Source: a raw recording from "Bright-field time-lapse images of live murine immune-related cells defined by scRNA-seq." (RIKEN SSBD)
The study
The depositors filmed single live mouse cells, isolated them with an automated cell picker and profiled them by single-cell RNA sequencing, which gave each cell its type. One set covers three cell lines (T cell, leukemia, hematopoietic progenitor); the other covers primary blood CD4+ T, CD8+ T and B cells.

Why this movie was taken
It is one of many recordings in a collection pairing label-free movies with sequencing-defined cell types; it was not chosen for any event and may be uneventful. This cell was typed as the leukemia line; imaging as a three-line mixture is inferred from the file name. Greyscale bright field, one focal plane, Nikon Ti2-E, 20x objective; brightness is optical contrast and depends on focus, not a reporter. 30 frames, 1 min apart, 0 to 29 min. The field is a 32 x 32 µm crop, enlarged 4x to 400 x 400 px (0.08 µm per pixel), with fixed contrast. The crop appears re-centred on the cell in each frame (inferred), so travel cannot be read. No treatment or control is recorded; medium, temperature and substrate are unknown.

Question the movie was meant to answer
No specific question is stated; what do the outline, surface and internal texture of this cell look like over 29 min, and do they change?

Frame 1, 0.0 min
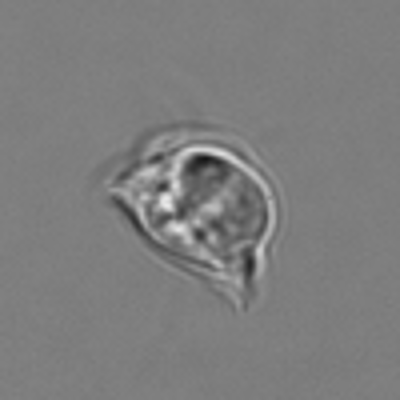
This mouse leukemia cell is adherent-looking and polarised rather than a resting sphere: its cortex bulges smoothly on one side and draws out into two pointed corners on the other, about 15 µm apart. In blood-lineage cells generally, an actomyosin cortex under the membrane tends to round the cell, while actin polymerisation pushes out protrusions and adhesions or retraction fibres hold corners out against that tension. The two tips here are probably such anchored or protruding points, although a single frame cannot say which, or which end leads. Very faint straight streaks reach a few micrometres beyond the bulging side and could be out-of-focus fibres.

Inside, a large, rounded, fairly smooth domain fills the bulging side and is probably the nucleus, which occupies much of the volume in leukemic blasts. Coarse, high-contrast granules crowd between it and the flatter side, as expected if mitochondria, vesicles and lysosomes are packed into the remaining cytoplasm; without labels they cannot be told apart, and focus affects their contrast. A faint fringe outside the bulge could be a thin membrane sheet or just diffraction.

The boundary is continuous, with no obvious blebs or fragmentation, so the cell looks intact. With no treatment recorded, the movie tests how far this cell spontaneously remodels its outline and interior over 29 min.

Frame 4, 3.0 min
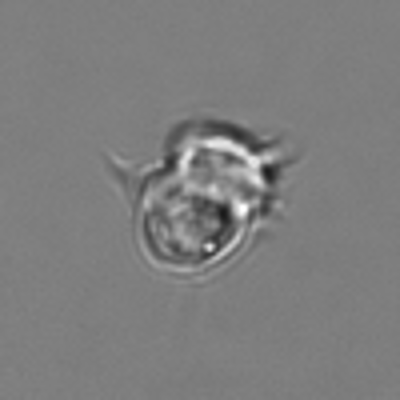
The leukemia cell is remodelling its whole cortex within single minutes, as an actively amoeboid blood-lineage cell would. Its two corners give way to a lens with one sharp tip at 1 min, then a rounded body drawn into a long point at 2 min. By 3 min it is a two-lobed body about 12 µm long, with fine spikes on the smaller lobe and another near the waist. Such speed suits actin polymerisation pushing out protrusions while myosin-driven contraction pulls others back; the spikes are probably filopodia or retraction fibres.

Faint straight streaks leave the smooth side each minute, roughly opposite the pointed or spiky side, and their direction swings as the points move. They may be fibres trailing from a rear, as at the rear pole in other recordings of this line; if so, the cell turns its front–rear axis repeatedly within 3 min.

The waist may be a contractile constriction, or a lobe lying at another height. Nothing shows a mitotic sequence, so division is unlikely. The corners were transient rather than lasting anchors. The smooth domain I called nucleus cannot be followed reliably: at 1 min a dark-rimmed ring about 4 µm wide stands there instead. Rolling of a loosely attached cell could add to these changes, and re-centring hides any travel.

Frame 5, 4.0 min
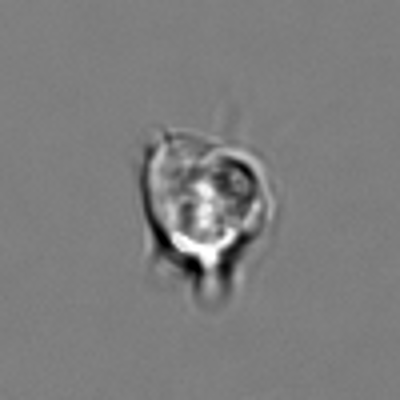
The leukemia cell has pulled its two lobes into one compact body, about 10–11 µm across, and now has a single stubby, blurred projection about 3–4 µm long. Within this minute the waist and side spikes have gone, so the constriction was transient, further weakening any reading of it as a division furrow. Cortical contraction probably gathered the body together, though a change in the cell's orientation could also hide a waist.

The projection resembles a uropod, the myosin-rich rear knob of many migrating leukocytes. However, a cluster of short straight streaks now leaves the opposite side, where other recordings of this line show such streaks trailing from the rear. The projection is therefore more likely a protrusion of the front, perhaps a lifted actin-rich sheet or fold; re-centring hides the direction of travel that would decide. Its blur suggests it lies above or below the focal plane, so it may not be attached to the substrate.

Inside, coarse bright granules line up toward its base, while a smooth-rimmed domain beside them could be the nucleus or another overlapping lobe.

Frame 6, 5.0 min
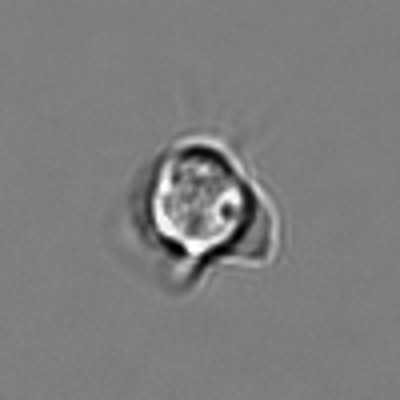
The leukemia cell is gathering its granular body into a tighter, rounder mass, about 8 by 9 µm, while spreading a thin, angular veil from one flank. The veil reaches roughly 2–3 µm beyond the body and looks clear of granules. This would fit a lamellipodium, where a dense actin meshwork pushes the membrane out and excludes organelles, although a membrane fold or a bleb-like lobe is also possible. The broad, flatter lobe on the other side has gone, probably drawn in by cortical contraction, and the body's stronger edge contrast suggests it is now taller or at a different focus.

The stubby projection persists but now tilts, so it outlasts the other protrusions of the last minute. The veil lies beside it, and several faint streaks still leave the opposite, smooth side. Both protrusions thus sit away from the streaks, as expected if the streaks trail from the rear and the veil and projection belong to a broad front. The smooth-rimmed domain is no longer distinct, making an overlapping lobe more plausible than a nucleus. A dark spot in a bright crescent near the veil could be a vacuole or granule, but focus alone could produce that contrast.

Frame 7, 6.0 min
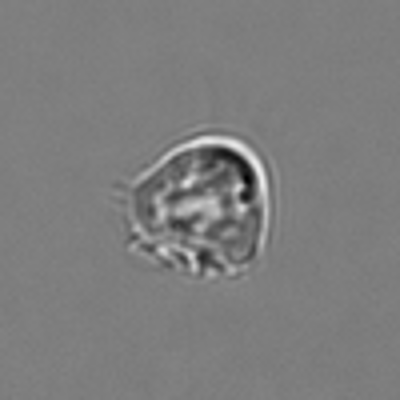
The leukemia cell has gone from a tight, tall-looking ball to a broader, flatter body about 11 µm across, with two very different margins. One side is a smooth, continuous arc. The opposite side, where the stubby projection stood, is now a band of short ridges and folds about 2 µm deep. Spreading probably combines relaxed cortical tension with actin-driven extension, and the softer edge contrast and more resolved interior fit a thinner cell, although a focus shift would look similar.

The folds could be actin-rich ruffles, or slack membrane left as the projection was drawn in. The projection's loss within a minute also argues against a uropod. Faint streaks still leave the smooth arc, so the folded flank remains the likelier front. The angular veil no longer stands apart from the body, so the cell has probably filled it or pulled it back. Fine fibres at one corner may be retraction fibres or filopodia.

A dark spot with bright flanks still lies near the smooth rim, making a real granule or vacuole somewhat more likely. No nuclear outline is clear.

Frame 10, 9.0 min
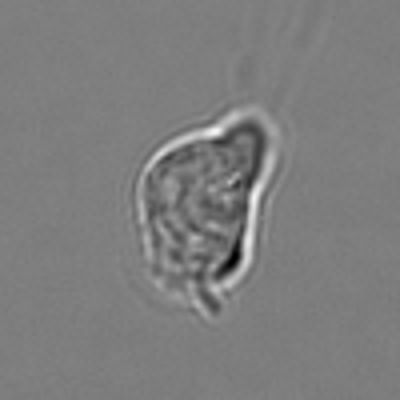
The leukemia cell keeps redirecting its protrusions and ends drawn out along a new axis, about 15 µm long, plus a thin stalk. At 7 min it pushes out a knob 2–3 µm wide from the formerly smooth arc while the folded margin opposite shrinks. By 8 min the knob has flattened and the body is a broad oval with a granular side lobe. By 9 min that lobe is gone, a broad blunt lobe stands at one end and a stalk about 2–3 µm long at the other. Local actin-driven or pressure-driven outgrowth with myosin contraction elsewhere would explain this, though rotation could contribute.

The faint streaks seen since the start of the movie now lengthen to at least 8 µm on the knob side, and one carries a bead-like swelling at 8 min. Straight fibres with swellings suit retraction fibres, the membrane tethers that extend from the rear of migrating cells (PMC11473597). In other recordings of this line such streaks leave a knobbed rear, so the knob and blunt lobe are probably the trailing pole; hidden travel prevents proof.

A compact dark spot stays near the rim at 7 and 8 min, supporting a real granule or vacuole; I cannot identify it securely at 9 min. The cell still looks intact.

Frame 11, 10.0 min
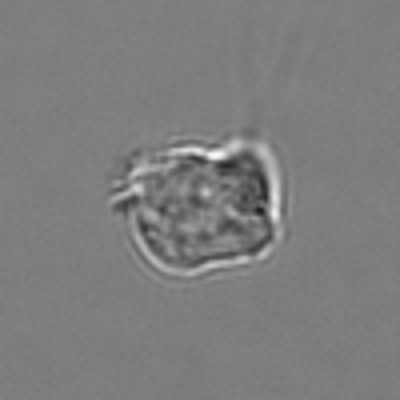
The leukemia cell has shortened its long axis from about 15 to 11 µm and become a compact, blunt-cornered body, probably because cortical contraction drew the ends together while the sides bulged. The single stalk is gone from its former end, and a cluster of fine, straight spikes, about 2 µm long, now projects from a neighbouring flank. Retraction fibres, left where membrane is pulled from the substrate, or filopodia built from bundled actin would both fit.

Clockwise rotation could have carried the stalk to that flank. However, the notch beside the broad lobe stays in nearly the same place, and the faint streaks still extend from that lobe's side, so local remodelling explains more than whole-cell turning. The streaks' persistence through this change slightly favours a lasting structure, possibly trailing fibres, but they remain out of focus.

The dark crescent under the rim has vanished, so it was probably a transient fold or focus effect. A compact dark spot lies by the lobe's rim, possibly the earlier granule.

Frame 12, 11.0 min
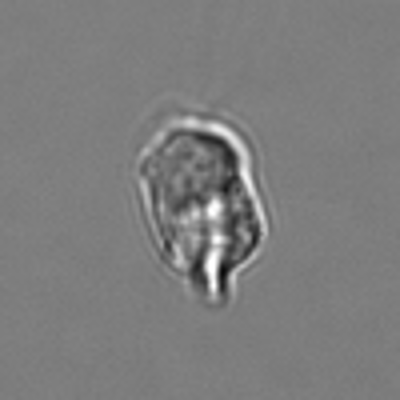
The leukemia cell has gathered into an elongated body about 12 by 10 µm, with one thick stalk reaching 2–3 µm beyond it, opposite a broad, smooth dome. Local contraction may have drawn the spiky flank into this stalk while the dome filled out, or a new protrusion may have risen at the stalk's place. The fine spikes are gone from their former flank. A roughly quarter-turn of the whole cell would carry that flank to the stalk and the blunt lobe to the dome, but the internal texture gives no support for such a turn, and the outlying streaks keep their direction. A swinging axis of protrusion is at least as likely.

The stalk's bright, dark-flanked core continues over the body, as a raised or tucked-under cylinder acting as a small lens would; granules near its base may share that effect. The streaks are fainter but still leave the dome. If they trail from the rear, the stalk lies on the front side and is an upstanding fold or sheet rather than a uropod, although travel is hidden. The compact dark spot cannot be traced.

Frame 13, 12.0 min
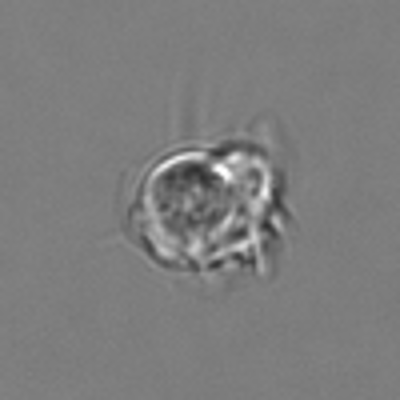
The leukemia cell has given up its stalked, elongated form and gathered into a rounder body, about 12 by 10 µm, with folded, spiky cortex along one flank. The thick stalk is gone within the minute; ridges and a straight rod about 2 µm long now lie near its former base. Actomyosin contraction probably drew the stalk in, leaving slack membrane to wrinkle, although actin-rich ruffles or a turn of the cell could give the same picture. The rim contrast has also reversed, so a change in height or focus contributes.

Inside, a rounded, finely mottled domain about 7 µm wide sits under the smooth arc, with a smaller lobe beside it. The domain could be the nucleus, revealed as the cell rounds, but it could equally be the main body seen beside an overlapping lobe.

The streaks stand out more clearly than at 11 min, again beyond the smooth arc and away from most of the folded flank, so their changing visibility probably follows focus rather than loss and regrowth.

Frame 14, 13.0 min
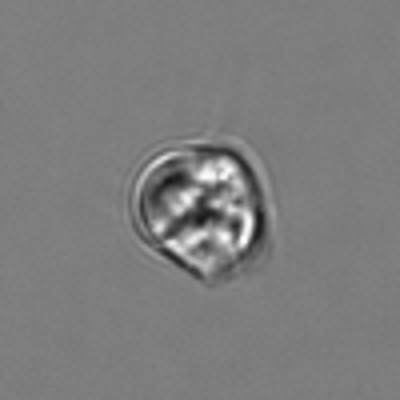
The leukemia cell has smoothed its cortex into a compact teardrop, about 10 µm wide and 11 µm long, with one blunt-angled point. The folds, straight rod and side lobe have all gone within the minute. Cortical contraction probably drew the protrusions in, while internal pressure filled out the slack membrane. The remaining point could be a last attachment resisting rounding, or the start of a protrusion; a turn of the cell could also have moved the folded flank out of view.

Inside, the finely mottled domain has given way to coarse bright patches separated by dark bands, one crossing the body from the rim. Organelles may have been redistributed, but a taller cell with overlapping folds, or a focus shift, could produce the same contrast. The nuclear reading at 12 min is therefore not supported here.

The paired outlying streaks are fainter but still leave the rounded side, opposite the point, so they survive the loss of every other protrusion. The unbroken outline still argues against lysis or fragmentation, and no furrow is visible.

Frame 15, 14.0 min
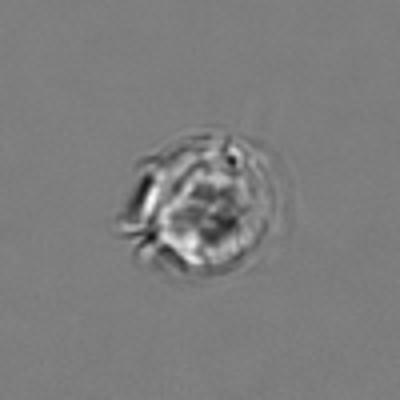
The leukemia cell has swung back from a smooth, tall-looking teardrop to a rounded body about 11 µm across, with its folds and spikes gathered on one flank. Its outline covers about the same area as a minute ago, so the cell has not clearly spread; the softer rim and finer interior, which resemble 6 and 12 min, may mean a lower cell or just a changed focus. The blunt point is gone. On the neighbouring flank, a straight ridge about 4 µm long stands beside several spikes fanning out 2–3 µm from one spot. The point may have frayed into retraction fibres as membrane pulled back, but new filopodia, an actin-rich ruffle seen edge-on or a turn of the cell are also possible.

A darker, mottled domain about 6–7 µm wide now lies within a paler peripheral band. Its similarity to the domain at 12 min partly revives the nuclear reading, with thin cytoplasm around it, but an overlapping thicker region would look alike.

A compact dark spot with a bright crescent is again visible near the smooth rim; it could be the earlier granule or vacuole, but continuity is unproven.

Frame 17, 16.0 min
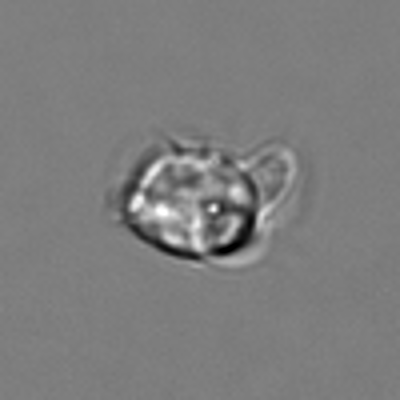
The leukemia cell now pushes out a smooth, rounded lobe, about 3 µm long and nearly free of granules, while its granular body tightens to about 10.5 by 9 µm. A bleb would fit: where the membrane detaches from its cortex, contraction-driven pressure inflates it with fluid cytoplasm before organelles enter. However, a thin pale margin continues from the lobe's base round the neighbouring flank, so the lobe may instead be the free part of an actin-driven sheet lying partly under the body. The lobe is absent at 15 min but appears next to a corner visible then, so it grew within a minute. One such lobe on an intact outline does not suggest apoptosis.

The spikes and ridge of 14 min had already gone by 15 min, when bright seams divided the body into lobes. One seam and its marginal notch persist at 16 min, so they are probably a real fold or cleft; there is still no evidence of division.

A dark spot at the seam's end is replaced by a bright one in a similar place as the rim contrast also reverses; this could be one granule at a different focus. The nucleus-like domain is no longer distinct, so its identity stays open. The outlying streaks cannot be made out at 15 and 16 min.

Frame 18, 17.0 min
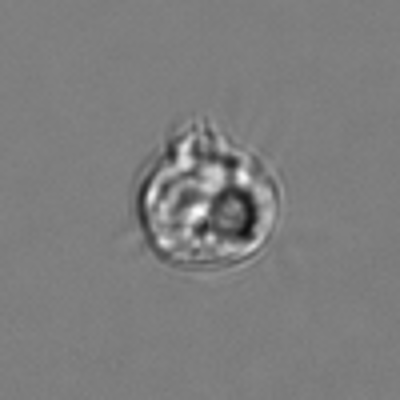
The leukemia cell has taken back its smooth side lobe and rounded into a body about 11 by 10 µm, with one flank drawn into a spiky crown about 2 µm high. The lobe's loss within a minute is quick but possible for a bleb, which a rebuilt, contracting cortex typically pulls in over 1–2 min (PMC4632591); a retracting sheet or a turn of the cell is also possible. The crown stands where a low ridge lay at 16 min, so membrane there may have gathered into ruffles and filopodia, or into retraction fibres.

Inside, a dark-rimmed ring about 4 µm across now lies in the part of the body that the seam cut off at 15 and 16 min. It may be that same lobe, now seen end-on above or below the rest. A large vacuole or macropinosome is possible, but a similar ring at 1 min, gone a minute later, makes a shifting lobe or fold the simpler reading.

The seam and its notch have gone, so the open cleft was transient or focus-dependent, and division remains unsupported. The outline is still intact.

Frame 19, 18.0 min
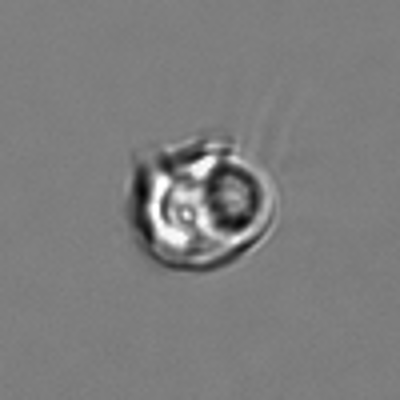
The leukemia cell has pulled in its spiky crown and keeps a compact body, about 11 by 10 µm, with only a low, folded ridge where the crown stood. Myosin contraction probably drew the spikes back, leaving slack or actin-rich membrane in the ridge. Their loss within a minute argues against firmly anchored fibres, although faint streaks are again visible beyond the neighbouring flank.

The dark-rimmed ring persists, now more complete and larger, about 4.5 by 5.5 µm, and lies roughly 1 µm closer to the ridge. Its survival through the crown's collapse favours a real rounded structure over a momentary fold. A swelling vacuole or macropinosome would fit the growth, but its mottled interior also allows a nucleus, or a lobe above or below the body; focus may exaggerate its size.

Beside it, a small bright spot now has a ring around it, probably a granule or vesicle slightly out of focus. The heavier rim contrast on the far flank suggests a steeper edge or changed focus.

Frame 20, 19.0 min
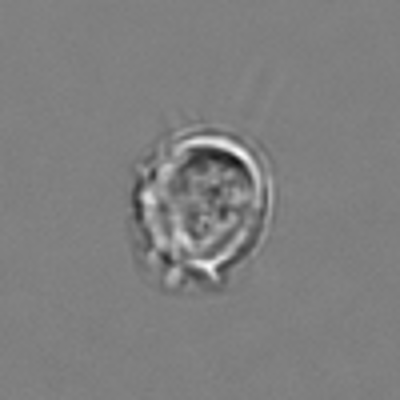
The leukemia cell has relaxed from a steep-edged, lobed body into a broader, probably flatter one about 11 µm wide, smooth along one arc and folded along the opposite flank. The ridge is gone from its former side, now part of the smooth arc. Short spikes, a small knob and a forked point have appeared around the neighbouring flank. Lower cortical tension with local actin-driven ruffling would explain this, but a turn of the cell could also have carried the ridge round. The faint streaks stay beyond the smooth side, so they probably do not move with the body.

The dark-rimmed ring has been replaced by a finely mottled domain about 7 µm across, like those at 12 and 14 min. This weakens my swelling-vacuole reading: the ring was more likely a lobe or part of the nucleus at another height or focus. The domain's return whenever the cell looks flat favours a nucleus, pushed toward the smooth side, though an overlapping thick region remains possible. The ringed bright spot cannot be traced.

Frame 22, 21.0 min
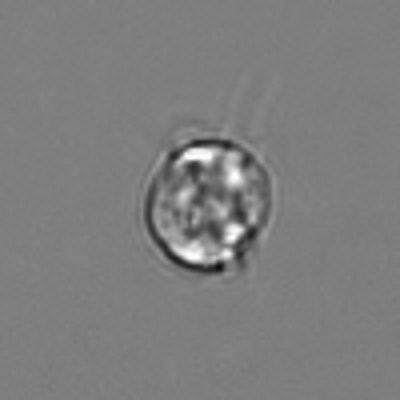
The leukemia cell makes its most extreme shape change so far, stretching to about 18 by 9 µm at 20 min and then rounding to about 10–11 µm by 21 min; its outline area falls by nearly a third, so it probably flattens and then heightens. The stretched cell extends a thin, nearly granule-free veil about 5 µm long, with a straight rod and fine spikes at the opposite end. The veil alone would suit an actin-driven front, but it lies on the side from which the streaks usually leave, and the spiky end is on the side that usually carries folds. Which end leads is therefore unclear: the cell may have reversed briefly, or stretched both ways. Myosin contraction probably then drew both ends in, leaving one notched, spiky spot on the rim; the steep edge and coarse bright patches suggest a taller cell. A brief tracking switch to another cell cannot be excluded, since the faint streaks vanish at 20 min and return.

Behind the veil, a mottled domain about 6–7 µm wide further supports a nucleus in the flattened cell. A ringed dark spot beside it is probably a granule or vacuole, but cannot be followed. A faint patch beyond the spiky end also disappears; shed membrane or debris are both possible.

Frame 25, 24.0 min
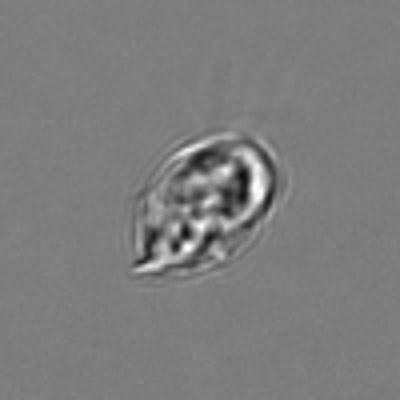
The leukemia cell is re-polarising from a near-sphere into a teardrop about 15 by 9 µm, and this time one pole seems to develop across successive minutes. The notched, spiky spot becomes a ridged pole at 22 min, a folded extension with a faint veil at 23 min and a single sharp tip at 24 min. The pole shifts steadily round by roughly a quarter-turn, while the faint streaks stay beyond the smooth dome side. A travelling polarity axis or a turn of the cell body could explain this; the internal texture changes too much to show which. The tip could be a myosin-contracted tail, but the veil at 23 min and the streaks on the other side make an actin-driven front more likely; travel is hidden.

At 23 min the cell looks flat, with a mottled domain under the dome and a dark spot in a 2–3 µm ring nearer the extension, much as at 20 min. This recurrence supports a nucleus and a real vacuole or granule, and makes my suggested tracking switch less likely. Two dark spots lie near the tip at 24 min, so which one it was is unclear.

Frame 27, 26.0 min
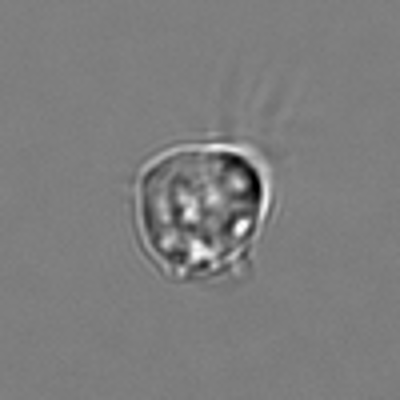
The leukemia cell dismantles its newly formed pole, passing from a teardrop through a two-cornered shape to a compact body about 11 µm across. At 25 min the single tip has been replaced by a straight edge about 5 µm long, with a pointed process of roughly 3 µm at one corner and a small knob at the other. An actin-rich edge under tension between two adhesion points would look like this, though a folded membrane ridge is also possible. By 26 min only short spikes and a small knob remain on the nearby flank, probably because the points let go and cortical contraction rounded the body.

At 25 min the mottled domain, about 6 µm wide, again fills the dome with a compact dark spot at its border toward the pole, strengthening the nucleus and granule or vacuole readings. After rounding, coarse patches hide the domain. A bright oval near the rim could be the same granule, but the reversed rim contrast points to changed height or focus, so I cannot link them.

The outlying streaks persist, clearer now, beyond the smooth side.

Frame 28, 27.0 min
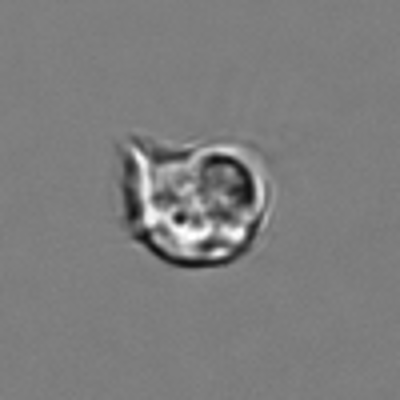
The leukemia cell breaks its rounded shape and polarises again, raising a straight, wall-like ridge about 6–7 µm long on one flank and a smooth, rounded lobe about 5–6 µm wide on the other. The ridge, with its pointed corner, resembles the tensed edge of 25 min, so the cell probably rebuilt or re-exposed a similar structure. It could be an actin-rich membrane fold seen edge-on, or an edge stretched between two attachments. The spiky flank of 26 min is now a smooth arc, so a partial turn of the cell may also have carried that cortex round.

The lobe rises where a dark crescent lay under the rim, meeting the body at a shallow notch. Its mottled interior makes a fluid-filled bleb less likely than a nucleus pressed against the cortex or a thicker overlapping lobe. A compact dark spot, about 1 µm wide, lies between lobe and ridge, much as at 25 min, supporting one lasting granule or vacuole. The outlying streaks have nearly faded, probably through focus.

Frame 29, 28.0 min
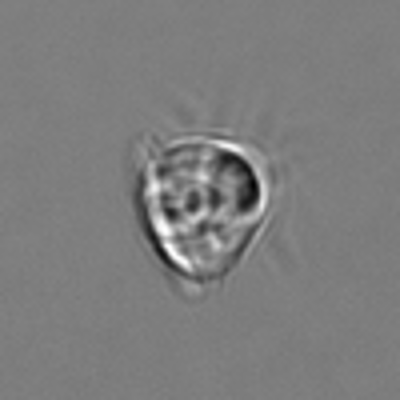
The leukemia cell takes down its wall-like ridge and fills the notch beside its lobe, becoming an egg-shaped body about 12 by 10.5 µm that narrows on the formerly rounded flank. Cortical contraction probably folded the ridge back into the surface while pressure pushed the notch outward, though tilting of the ridge could also hide it. Faint spikes where its pointed corner stood may be retraction fibres or filopodia, and a faint knob lies beyond the narrow end.

The side lobe now sits almost flush with the body, but a dark crescent with a curved lower border remains in nearly the same place. A partly merged lobe or a nucleus against the cortex both fit; a quickly emptied bleb fits less well.

Several dark spots about 1 µm wide now lie mid-body, so the single granule I favoured cannot be singled out. The outlying streaks return as a fan around the smooth side, which suits fibres radiating from the cell better than fixed tracks, but diffraction from surface folds remains possible.

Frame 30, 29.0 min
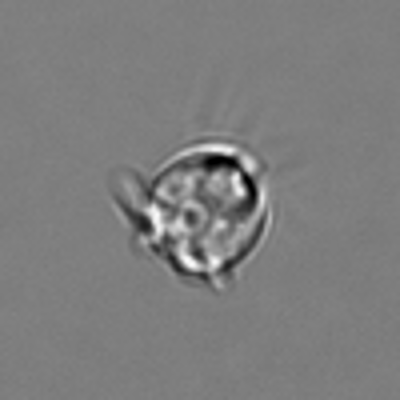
The leukemia cell ends the movie still remodelling: its egg-shaped body rounds to about 10 by 11 µm while one flank puts out a thin, leaf-like process roughly 4 µm long and 2 µm wide. The process looks free of granules, as expected for an actin-filled sheet or a folded ruffle; a drawn-out tail is also possible. It stands a few micrometres from the earlier faint spikes, so it may have grown from them or come into view as the cell turned. The narrow end has filled out, probably through cortical contraction, and keeps a short spike near its former knob.

The dark crescent persists under the smooth rim, now broken by a bright patch, favouring a lasting lobe or fold but not proving a nucleus. A dark spot in a 2 µm ring stands out mid-body, again suggesting a granule or vacuole. The outlying streaks remain.

Over 29 min, the cell repeatedly polarised and rounded without visible division or lysis.

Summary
This leukemia cell behaves like an amoeboid blood-lineage cell: probably, actin polymerisation pushes out sheets and spikes while actomyosin tension rounds the body. It never held one shape for long. It began polarised with two corners (0 min), became two-lobed (3 min), then gathered in and spread again (4–6 min). It lengthened to about 15 µm with a stalk by 9 min, and that axis shortened to 11 µm by 10 min. Folded or spiky flanks then alternated with smoother outlines, and a smooth lobe, a bleb or a sheet, lasted about a minute at 16 min. The largest change was stretching to about 18 µm at 20 min and rounding to 10–11 µm at 21 min. A pole then developed over 22–24 min and was dismantled by 26 min. A wall-like ridge rose at 27 min, and a leaf-like process projected from a rounded body at 29 min. Behind this variety one feature lasted: faint straight streaks, probably trailing retraction fibres, left the smooth side in most minutes, while folds and protrusions mostly formed elsewhere. The cell may therefore keep a rear and keep re-forming its front. It showed no division, fragmentation or lysis. Focus and hidden travel limit this reading.

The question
The movie answers partly. The outline clearly changes, mostly within single minutes: cornered at 0 min, elongated with a stalk at 9 min, nearly circular at 21 min and rounded with a process at 29 min. The surface usually combines a smooth arc with a flank bearing spikes, folds or a process, clearest at 6 and 29 min. The internal picture also changes, from granules beside a smoother domain (0 min) to a mottled domain (14 min) and coarse patches (21 min), but height and focus could cause much of this. The nucleus and granules remain unconfirmed. Three other leukemia-line recordings show the same mixture of folded flank, smooth side and streaks; one T-line cell stayed nearly round without streaks, but a progenitor cell also put out folds. So few cells cannot show whether these features distinguish leukemia cells.

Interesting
1. The streaks swing with the smooth side over 1–4 min, then keep one side in 21 of 26 frames from 4 min on; they are lost at 15–16 and 20 min. In sibling leukemia cells beaded streaks leave the knobbed or granular rear, in other directions, so a fixed optical artefact is unlikely. Retraction fibres at a lasting rear would fit. Confidence is moderate for fibres, low to moderate for the rear. Uncropped tracking, a membrane dye and z-stacks would test this.

2. The cell tends to look coarse and contrasty when its outline is small and fine-textured when it is large (rank correlation about −0.66 over 30 frames), as swings in height would produce. The mottled domain 6–7 µm wide recurs at 14, 19, 20, 23 and 25 min, but at 14 and 25 min the cell was not unusually broad, so focus also matters. Confidence is moderate for the pattern, low for changing cortical tension as the cause. A DNA dye with z-stacks would separate height from focus; myosin inhibition would test contraction.

3. The pole of 22–24 min shifts by about a quarter-turn while the streaks stay put. Polarity may travel around the cortex, or the cell body may turn against anchored fibres; the internal texture does not show a turn. Confidence is low to moderate. Faster imaging of labelled F-actin and myosin, with an internal marker of orientation, would distinguish them.

